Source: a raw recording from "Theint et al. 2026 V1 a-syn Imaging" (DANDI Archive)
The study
The authors inject alpha-synuclein pre-formed fibrils, which seed aggregates, or a control solution into primary visual cortex (V1) of Thy1-jRGECO1a mice, then image the awake mice through a cranial window over the following months, as a model of Lewy body dementia.

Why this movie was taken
It is one of many recordings made to measure spontaneous and visually evoked activity; it was not chosen for what it shows. The mouse is head-fixed before a black screen, 5 months after injection; whether it got fibrils or control is not stated. Two-photon imaging, 63 µm deep in V1. jRGECO1a brightens in neurons and their processes when they fire; it does not report aggregates. Left: fluorescence. Right: dF/F in the same field against each pixel's 30th percentile in this clip, black 0% to white +72%; faint flickering grain is photon noise. Pixels 1.1 µm. Recorded at 10 Hz, 4 raw frames averaged per frame (0.4 s), so fast events are blurred; 150 frames, 0 to 59.6 s, cut from raw frames 1968-2567 of 3000. Frames rigidly aligned and smoothed; motion in depth remains and bleaching is uncorrected. No stimulus is given.

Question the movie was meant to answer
Which neurons or processes are active without visual stimulation, how often, and is any activity shared across the field?

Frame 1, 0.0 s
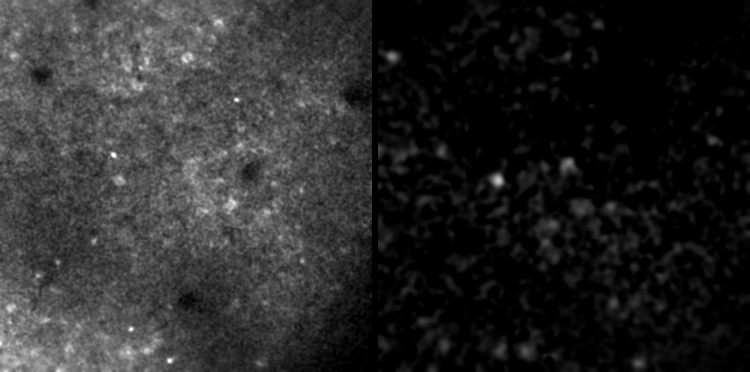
This is superficial visual cortex in an awake mouse, probably layer 1 or its border with layer 2, where apical dendrites of deeper pyramidal neurons branch among incoming axons. Most of the jRGECO1a signal is a fine haze of neuropil too thin to resolve. Compact spots and a few small rings within it could be dendrites in cross-section or small cell bodies with dim nuclei. Round dark gaps are probably penetrating blood vessels, which carry no indicator. The tiniest, brightest specks may be indicator or pigment trapped in lysosomes, so brightness alone does not show firing.

When a neuron spikes, or a dendrite is strongly driven, calcium enters through voltage-gated channels, binds jRGECO1a and brightens it; the signal fades as calcium is pumped out. Even without a stimulus, cortical input and arousal can drive such events. The recording asks whether they occur singly or together; it cannot show aggregates, and this mouse's treatment is unknown.

At this moment activity is sparse. One compact structure is clearly above baseline and coincides with a resolved spot in the fluorescence, so its calcium is probably raised; a second nearby and one near the field's edge are weaker. Faint patches of neuropil may be slightly active, but most of the field is near baseline, with no shared event.

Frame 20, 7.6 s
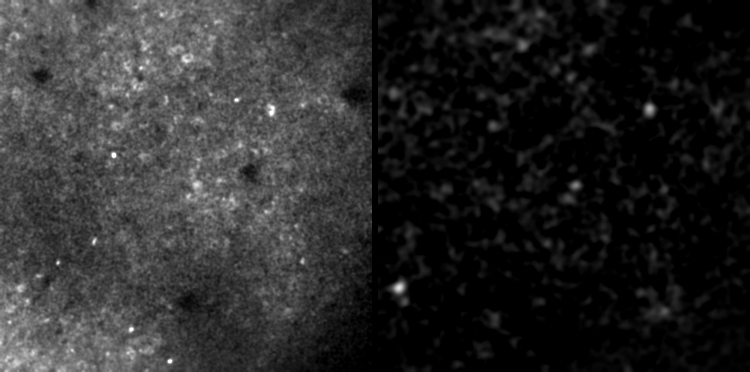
Individual dendrites or small neurons are activating briefly and largely in turn. The structure active at the start is quiet by 1.2 s and active again at 6.4-6.8 s; another, beyond the central vessel, is raised around 1.2 s and more weakly at 5.2 s. Such returns to the same place favour real calcium transients over noise. The strongest transient of the interval comes from a structure below the central vessel, which reaches the top of the scale at 1.6 s, stays high at 2.0 s and is nearly quiet by 2.4 s, as expected for a short firing burst followed by calcium clearance.

At 4.0 s a ring-shaped profile beside the vessel brightens sharply while a few neighbours rise weakly. These could share an input or belong to one branching dendrite. Around 5.2 s a short elongated segment is raised, possibly a dendrite lying in the plane. Now two distant structures, one paired and one near the field's edge, are active as the earlier ones rest.

The neuropil also swings across the whole field, with lows at 1.2 and 4.0 s and highs at 4.8 and 6.8 s. Focus slips briefly near 3.6 s, but the swings continue in frames of steady focus, so fine axons and dendrites may be activating together.

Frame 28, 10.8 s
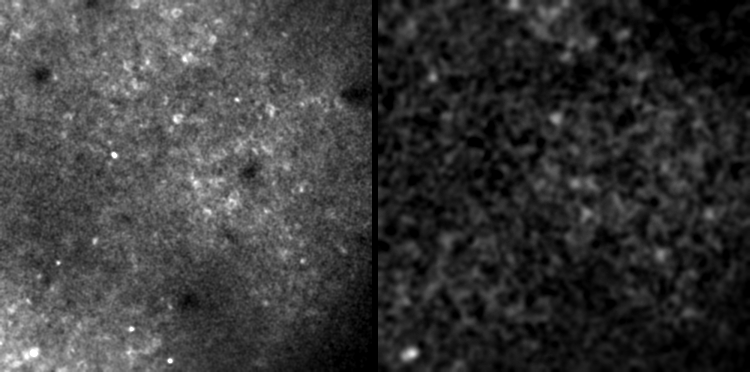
The neurons move from scattered single transients to a brief cluster of activity, the best candidate yet for a shared event. The two structures active at 7.6 s fade over the next second: the one beyond the central vessel is already dimmer at 8.0 s, the edge one still strong, and both are low by 8.8 s. At 9.6 s most of the field is near baseline, though a structure at its upper edge has begun to rise. At 10.0 s that structure, another in the upper field and one beyond the central vessel are strongly active together, with weaker neighbours. Most are falling at 10.4 s, though the upper-edge one holds, and all are low by 10.8 s, as a ring-shaped profile and a distant corner structure brighten in turn.

The neuropil rises broadly only as this cluster fades, at 10.4 s and further at 10.8 s. Common synaptic input or an arousal change could drive both, probably through many axons and dendrites too fine to resolve. The fixed pattern of rings stays in focus between 10.4 and 10.8 s, so motion in depth is not needed to explain the diffuse rise.

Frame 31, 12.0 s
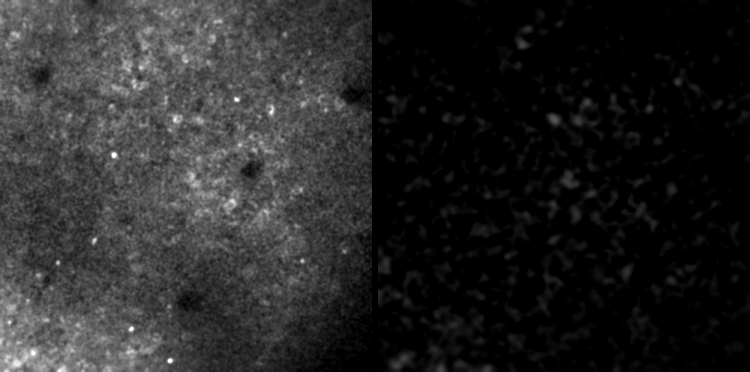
Local transients continue beneath two field-wide swings of the neuropil, which strengthen the case for shared activity among fine processes. The ring-shaped profile raised at 10.8 s stays above baseline through 12.0 s, as lingering or repeated firing would produce, while the corner structure dims by 11.2 s. At 11.6 s a resolved structure above and beyond the central vessel brightens sharply, with a ring-shaped profile beside the edge vessel. Both are nearly gone one frame later, so any firing was probably brief.

The neuropil drops at 11.2 s, rises again at 11.6 s, especially around the central vessel, then falls by about 11% across the field by 12.0 s, when no structure stands out. Calcium clearance can be this fast: in anaesthetised Thy1-jRGECO1a mice the signal in V1 neurons halves within 110-180 ms of a response (PMC6181368). Rings are as well resolved at 12.0 s as at 11.6 s, and trapped specks keep much the same brightness, so a depth shift explains little of the fall. Many axons and dendrites therefore probably became active and fell silent together, though nothing here shows what drove them.

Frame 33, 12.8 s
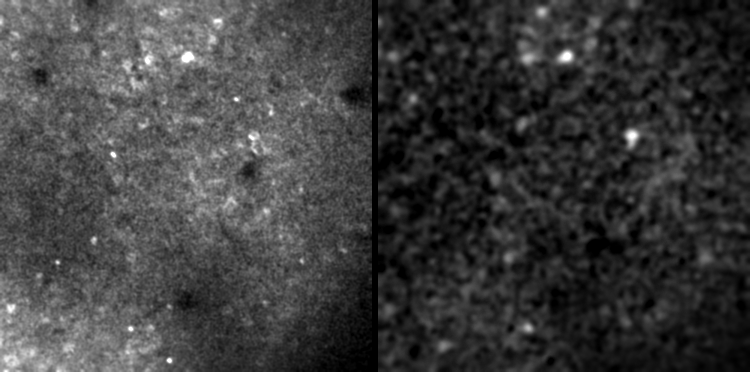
Two structures, probably dendrites in cross-section or small cell bodies, now activate strongly together. One lies near the upper edge and the other just above the central vessel. Neither stood out at 12.0 or 12.4 s, but by 12.8 s both rise to the top of the scale and match resolved profiles in the fluorescence. Such a fast onset fits calcium entry during a short burst of spikes or strong dendritic drive. A few neighbours of the upper one rise weakly and could share its input, but two coincident structures could also be chance.

Weaker signals at 12.4 s, near the upper edge and in the lower field, largely fade as these appear, so activity is still changing hands quickly. The neuropil recovers from its 12.0 s low in two steps of about 6% each. The tissue does move here: rings and other profiles are blurred at 12.4 s and still somewhat at 12.8 s. Focus has not returned while the neuropil climbs, so refocusing does not account for the rise; an arousal change accompanying the movement could drive it, but the mouse's behaviour is not recorded.

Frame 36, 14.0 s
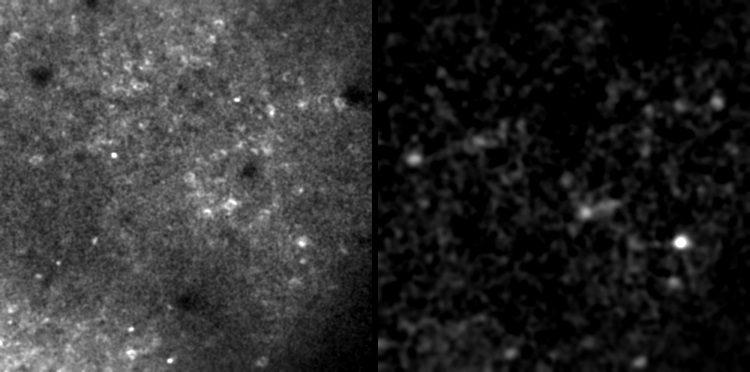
Several neurons or dendrites activate at once across the field, then activity shrinks back to one or two sites. The pair active at 12.8 s fades by 13.2 s, when about fourteen others are raised: one near the upper edge, a ring-shaped profile left of the central vessel, several around that vessel and one at the far lower edge among them. Most fade by 13.6 s, but the ring stays strong, suggesting repeated firing, before it too falls at 14.0 s. Its persistence in place favours a real transient over noise.

The neuropil is high throughout this cluster, at 12.8-13.2 s, and still raised at 13.6 s. Local activity and the diffuse signal thus rise together, as a shared input reaching many cells and fine processes would produce. It is the strongest candidate so far.

At 14.0 s a compact structure toward the field's edge, only weakly raised a frame earlier, brightens strongly. Below the central vessel a spot with a short tail rises, perhaps a dendrite lying partly in the plane. The neuropil falls over the same second without a matching loss of focus, so the drive to many processes probably ends here.

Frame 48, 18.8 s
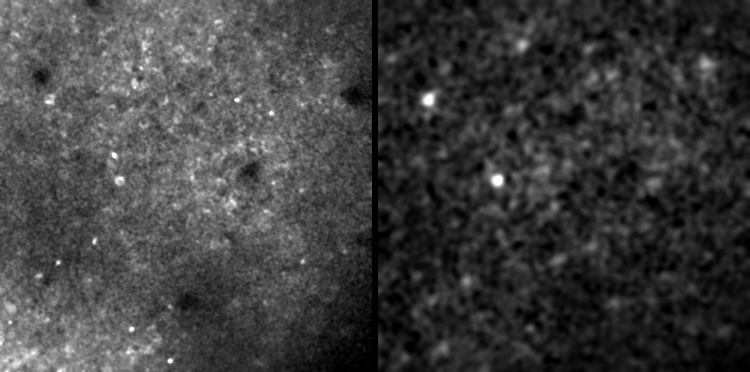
The cortex falls back to sparse, local activity, then the neuropil rises broadly as two structures fire. The structure bright at 14.0 s is quiet by 14.8 s. A ring-shaped profile below the central vessel fires twice, near 14.4 s and again at 15.6 s, when another structure just above the vessel joins it. This ring sits where I saw the "tail" at 14.0 s, so that tail was probably at least partly a separate neighbour, not one dendrite. A structure higher in the field, above the central vessel, is the strongest source, reaching the top of the scale at 15.2 s and again at 16.0 s, with a dip between, as two separate bursts would give.

At 16.4 s it is fading and the other two are quiet. The tissue also looks blurred then, so motion may have hastened their loss. Little is active at 17.2 s.

By 18.0 s several sites rise weakly, and by 18.8 s two brighten strongly, one below the upper-left vessel and one between it and the central vessel, the site active at 0.0 and 6.4 s. Their rapid onset fits burst-driven calcium entry. The neuropil rises about 7% with them while focus is steady, so common synaptic input or arousal is the likelier source.

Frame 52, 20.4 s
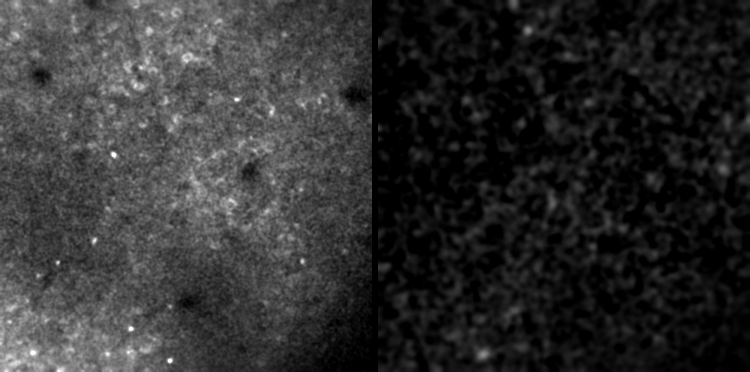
The pair active at 18.8 s goes quiet, and a looser group of neurons or dendrites then rises briefly before the field returns to low activity. At 19.2 s the structure between the two vessels has fallen steeply and the upper-left one more slowly, while one near the upper edge strengthens. By 19.6 s the pair has faded into the background, as expected for short bursts followed by calcium clearance.

At 20.0 s a ring-shaped profile in the upper field, probably a small cell body with a dim nucleus, rises moderately with at least three others, distributed widely across the field, and a weak neuropil increase. By 20.4 s all drop nearly to baseline and the neuropil falls with them by about 5%. Rings are equally well resolved before and after, and the upper one stays visible without raised dF/F, so this is better read as calcium clearing in many places than as a depth shift. The 20.0 s cluster is therefore a modest candidate for shared input, and the resting ring shows that a visible cell body need not be firing.

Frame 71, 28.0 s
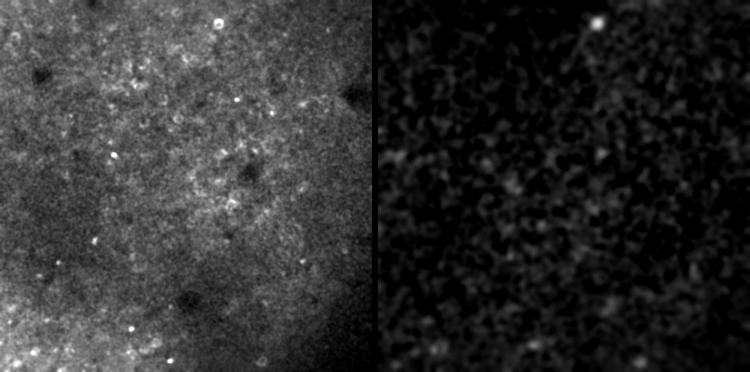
Single neurons or dendrites keep firing in turn, mostly without their neighbours. At 21.6 s the field is nearly silent, and at 22.8 s two distant structures rise modestly. From 23.2 s the neuropil rises broadly with several weak sites, and a compact structure in the upper field becomes strong at 23.6 and 24.0 s. It is gone by 25.6 s, when one above the central vessel is raised instead.

At 28.0 s a ring near the upper edge becomes the dominant source. Its bright rim and dim centre fit a small cell body with indicator kept out of the nucleus, and its isolated rise suggests a burst of spikes more than motion.

Two sites return: one up and right of the central vessel at 24.0 and 26.8 s, and one at the lower edge at 23.6-24.0 and 28.0 s. The first was also resolved at 20.4 s without raised dF/F, so its later rises are probably calcium. The neuropil sinks to a low at 26.4 s and stays low through 27.6 s while rings are well resolved, so this looks like a true lull in the fine processes, not a loss of focus.

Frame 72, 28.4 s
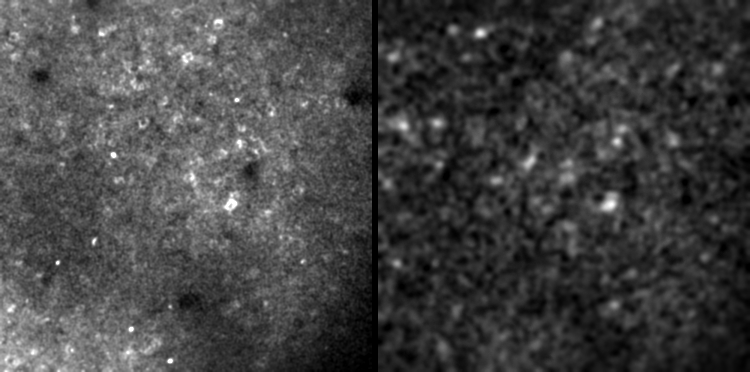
The cortex switches from one dominant neuron to many active sources, the clearest shared event so far. The ring near the upper edge falls to about half its peak in one frame, well within what jRGECO1a clearance allows, so a spike burst at 28.0 s remains the best reading.

A ring just below the central vessel, probably a small cell body, becomes the strongest source. It was already partly visible with little raised dF/F, so calcium entry explains its rise. About fifteen sites are active at once, above that vessel, near the upper edge and toward the left edge among others, while the neuropil brightens everywhere by about 10%. Shared input or arousal could recruit fine processes and a small fraction of cell bodies together.

The fixed pattern of rings is as well focused as a frame earlier and trapped specks, which cannot respond to calcium, do not brighten with the neuropil over the clip so far, so a depth shift is an unlikely cause of the field-wide rise. One ring in the upper field is clearly resolved with only modest dF/F, so recruitment is selective and visibility alone is not evidence of firing.

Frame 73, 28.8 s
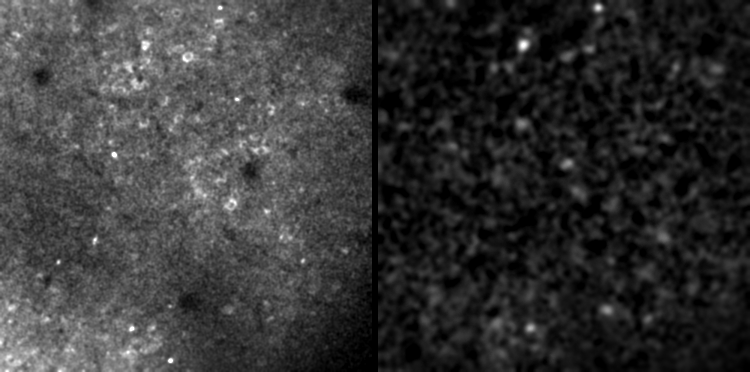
The shared episode ends within one frame, as brief firing followed by fast clearance would. The ring below the central vessel drops close to baseline yet is still resolved, now as a cleaner rim around a dim centre, as a small cell body at rest would look. The sources above the vessel and toward the left edge fade at the same time, and the neuropil falls by about 6%. Rings remain as well focused as before, and in other Thy1-jRGECO1a mice the signal halves within 110-180 ms (PMC6181368), so joint calcium clearance is enough to explain the fall. A field-wide drive that stops abruptly would end in many cells at once.

Against this darker background, a compact structure in the upper field brightens strongly, with a smaller one at the upper edge and weak ones in the lower field. The first, probably a dendrite or small cell body, sits where one fired at 23.6-24.0 s and was already faintly raised at 28.4 s, so it is probably the same cell or process bursting again as the others fall silent.

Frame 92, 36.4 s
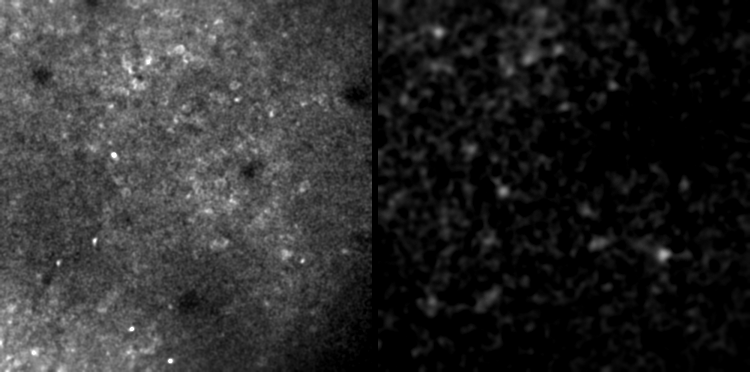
The cortex has another broad activation, then individual neurons or dendrites take over in brief, changing sets. The compact structure bright at 28.8 s is still strong at 29.2 s. At 29.6 s about sixteen sites rise together, in every part of the field, with an 8% neuropil rise. Focus slips slightly in that frame, so motion may add to it, but the pattern repeats that of 28.4 s, which had none. By 30.4 s only a few remain, led by the ring below the central vessel; the field is low again at 31.2 s.

The site between the upper-left and central vessels, active at 0.0, 6.4 and 18.8 s, then fires its longest burst, at the top of the scale at 31.6 and 32.0 s and fading at 32.4 s. At 32.8 s a structure toward the left edge brightens strongly.

At 34.0 s the tissue blurs and the strongest signal sits on the rim of the upper-left vessel, where slight motion would raise dF/F without firing. By 34.4 s rings are sharp again yet almost nothing is active, a real lull. An elongated profile below the central vessel is then strong at 34.8 s and raised again at 36.0 s, so it is probably recurrently active. At 36.4 s a resolved structure below and beyond it is the strongest source.

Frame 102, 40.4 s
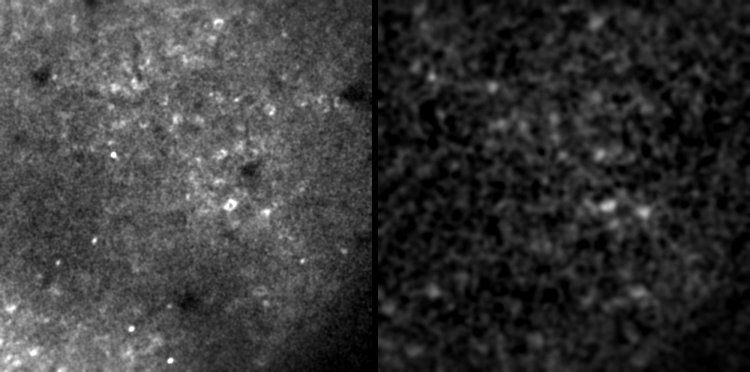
The cortex stays in its sparse mode, but one neuron now gives the clearest case for a real calcium transient. A ring above and beyond the central vessel, probably a small cell body, is resolved at 38.4 and 39.2 s with little raised dF/F, brightens strongly at 39.6 s, stays high at 40.0 s and is largely back down at 40.4 s while still resolved. Since it stays in view throughout, a spike burst followed by clearance explains this better than motion in depth. It is probably the site raised at 7.6, 11.6, 24.0 and 26.8 s.

Before it, the field is nearly quiet at 38.4 s, and a structure just above the central vessel flares to the top of the scale at 38.8 s, is fading at 39.2 s and is low by 39.6 s, so activity passes between neighbours.

At 40.4 s the ring below that vessel, active at 28.4 and 30.4 s and faintly resolved since 37.2 s, rises with a neighbour and a weaker source above the vessel. The neuropil rises about 6% with them and focus is unchanged, so shared input is a reasonable reading.

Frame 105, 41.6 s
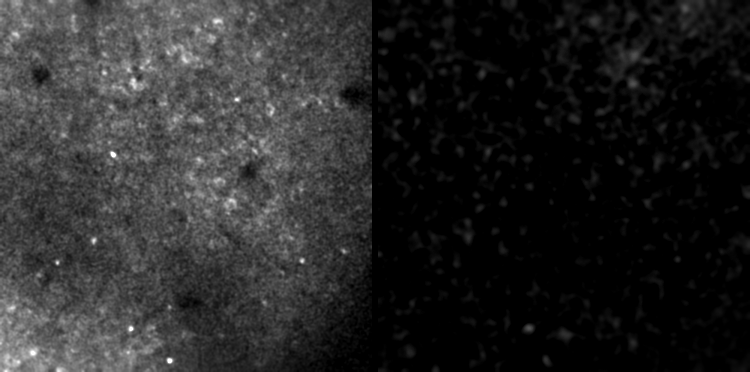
The local transients end, the tissue moves briefly, and the cortex then enters a lull. The ring below the central vessel and its neighbour fade strongly by 40.8 s while both remain visible, which fits calcium clearing after a brief burst; the indicator is fast enough for this in one frame.

At 41.2 s a few separate structures rise modestly, one of them left of the central vessel, but rings blur and a compact speck, probably trapped indicator or pigment that cannot fire, is stretched along one direction, as movement would do. The neuropil falls first in the lower field, by about 4-5% at 41.2 s, then almost everywhere by 41.6 s, leaving only weak signal toward the upper far corner. The uneven fall during the movement could mean that the tissue tilts or bends, or that activity ends in the lower field first.

By 41.6 s rings are resolved again, yet no structure is active and the neuropil is still low. The near-silence therefore outlasts the blur and is probably a real pause in firing across the imaged patch, though the movement may mark the change of state that brought it on.

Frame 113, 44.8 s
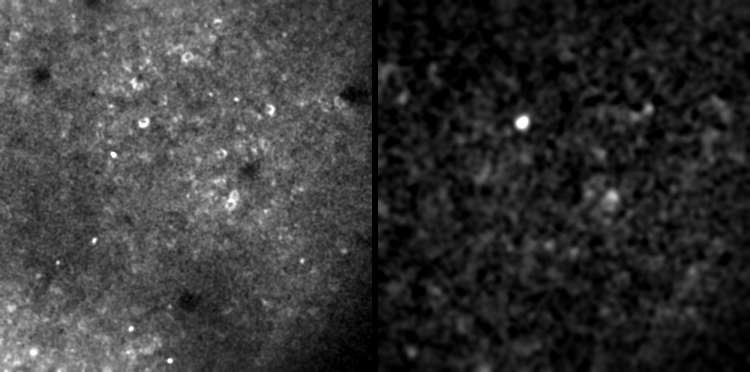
The cortex emerges from its lull and returns to sparse firing, with one neuron now dominating. The neuropil reaches almost zero dF/F at 42.0 s, when rings are already in focus, then recovers gradually over the next two seconds. Because focus hardly changes, returning activity in fine axons and dendrites explains that recovery better than refocusing. At 43.2 s a loose group between the upper-left and central vessels rises weakly but does not last.

The ring above and beyond the central vessel, probably the neuron active at 39.6 s, is moderately raised at 43.2 s and strongly at 44.4 s, then falls through 44.8 s while still resolved. It probably fires repeatedly.

At 44.8 s a ring between the two vessels flares to the top of the scale. Its faint outline was already present at 42.8 and 44.4 s with little raised dF/F, so a spike burst in a small cell body explains this better than motion. The paired rings below the central vessel rise more weakly, with a 5% neuropil rise in the same frame; shared input is possible.

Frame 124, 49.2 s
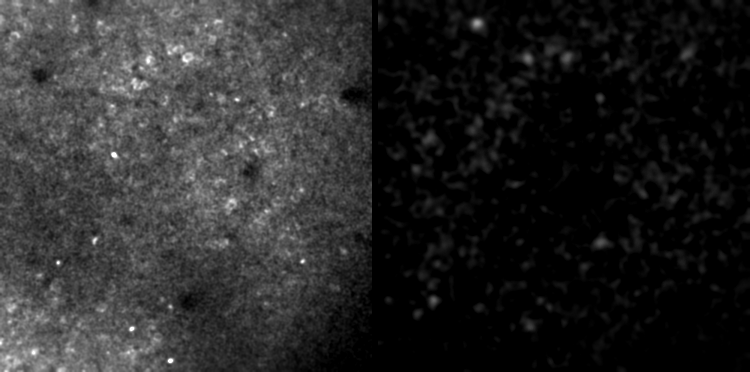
Small groups of neurons or dendrites now activate in quick succession, and the ring below the central vessel gives a convincing pair of calcium transients. It is resolved with little raised dF/F at 45.6 s, rises at 46.0 s, peaks at 46.4 s, dips at 46.8 s, peaks again at 47.2 s and decays over the next second while staying visible. That fits two spike bursts in a small cell body about 0.8 s apart, each followed by clearance. The ring in the upper field is visible but quiet at 47.2 s, strong with a neighbour at 48.4 s, and only weakly raised at 49.2 s.

Their partners differ. A structure beyond the central vessel is active at 45.6 s, one at the left edge joins the lower ring at 46.4 s, two above the vessel accompany its second burst at 47.2 s, and separate upper-field sites accompany the 48.4 s burst. The neuropil rises with each group, most at 46.4 s, by about 8%, and falls between them without a matching loss of focus. A field-wide drive probably waxes and wanes here, with different cells joining it each time.

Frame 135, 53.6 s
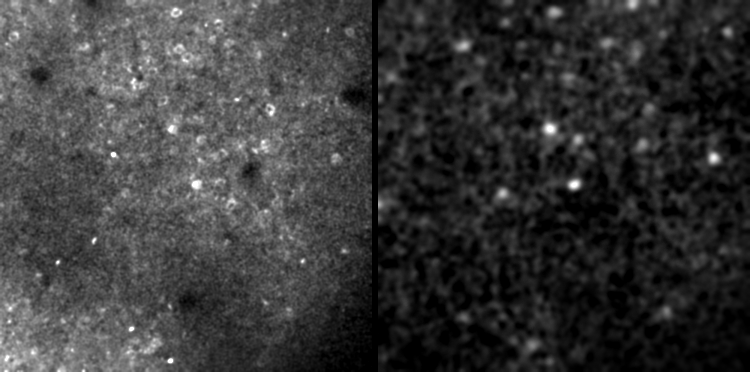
Firing drops almost to nothing, passes through single structures in turn, and ends with several neurons or dendrites active together. At 50.0 s the neuropil is near its floor while rings are sharply resolved, so this is a real lull; by 50.8 s it recovers and a compact structure between the upper-left and central vessels flares. It stays strong at 51.2 s, consistent with sustained or repeated firing, and is gone by 52.0 s.

A ring toward the lower left is raised at 51.2 s, low at 51.6 s and raised again at 52.0 s, when one below and beyond the central vessel becomes the strongest source. One near the upper edge is faintly resolved at 52.0 s, raised at 52.8 s, then quiet but still visible at 53.6 s, favouring a real calcium transient.

At 53.6 s two structures left of the central vessel and one toward the far edge brighten strongly, with many weaker sources and a higher neuropil. One of the pair was already rising at 53.2 s, and focus does not change, so calcium entry explains the group and shared input is plausible. The resolved ring below the central vessel stays quiet, so recruitment is selective.

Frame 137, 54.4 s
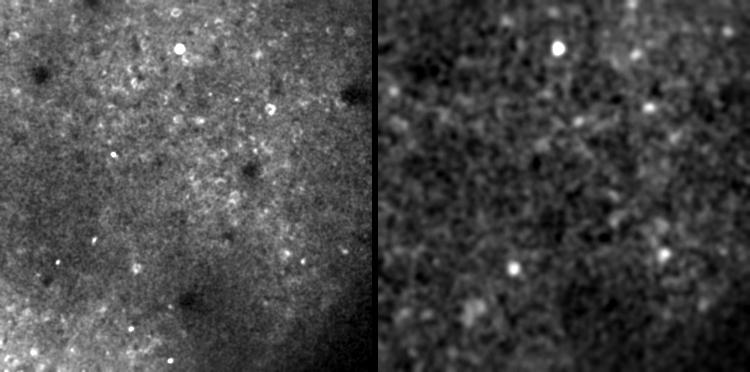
One neuron in the upper field now gives the strongest response, within the highest neuropil signal so far. Its ring is resolved at 53.6 s with little raised dF/F, brightens clearly at 54.0 s and passes the top of the scale at 54.4 s. A stepwise rise over about 0.8 s fits calcium building up during a sustained or repeated spike burst better than motion, especially as the touching ring beside it stays visible and changes far less. Its dim centre looks filled in because the whole cell now exceeds the display ceiling, so this does not show nuclear calcium.

The three structures strong at 53.6 s fall by 54.0 s, two of them steeply, as fast indicator clearance allows. At 54.4 s the ring above and beyond the central vessel, resolved throughout, also rises. Two lower-field sites brighten too: one is the structure active at 52.0 s below and beyond the central vessel, the other, toward the lower left, was quiet then. The neuropil is now about 16% above its resting level everywhere while focus holds, so a shared drive probably reaches many processes and recruits a few of the cell bodies.

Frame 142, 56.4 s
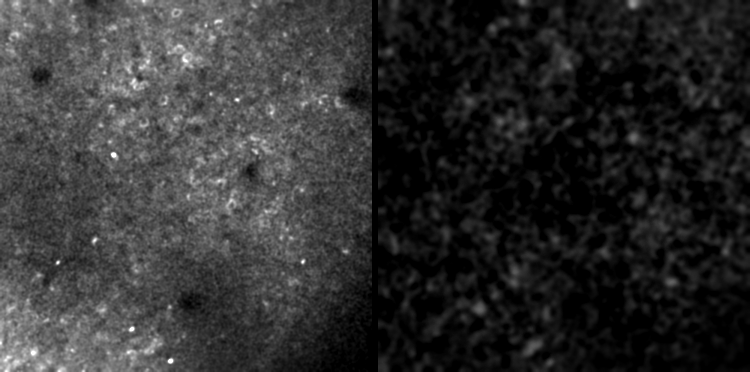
Activity passes between individual neurons, and the ring near the upper edge, probably a small cell body, gives one of the clearest transients yet. It is resolved and already moderately raised at 54.4 s, after a smaller rise at 53.6 s, becomes strong at 54.8 s, stays at the top of the scale through 55.6 s, falls by more than half at 56.0 s and is at baseline by 56.4 s while still visible. Sustained or repeated spiking followed by clearance explains this better than motion.

Meanwhile, the strong upper-field ring fades over two frames, its centre reopening as it drops below the display ceiling. The lower-left site stays bright at 54.8 s as the neuropil falls, then fades, so it too was probably firing.

At 55.6 s two lower-field sites rise with another neuropil peak. One weakens by 56.0 s as the other strengthens, and a structure between the upper-left and central vessels flares, suggesting that individual cells follow their own timing within the shared rise. All are quiet at 56.4 s as the neuropil falls by about 6%. Many rings are sharply resolved then, so this joint fall is probably a real pause in firing, not a depth shift.

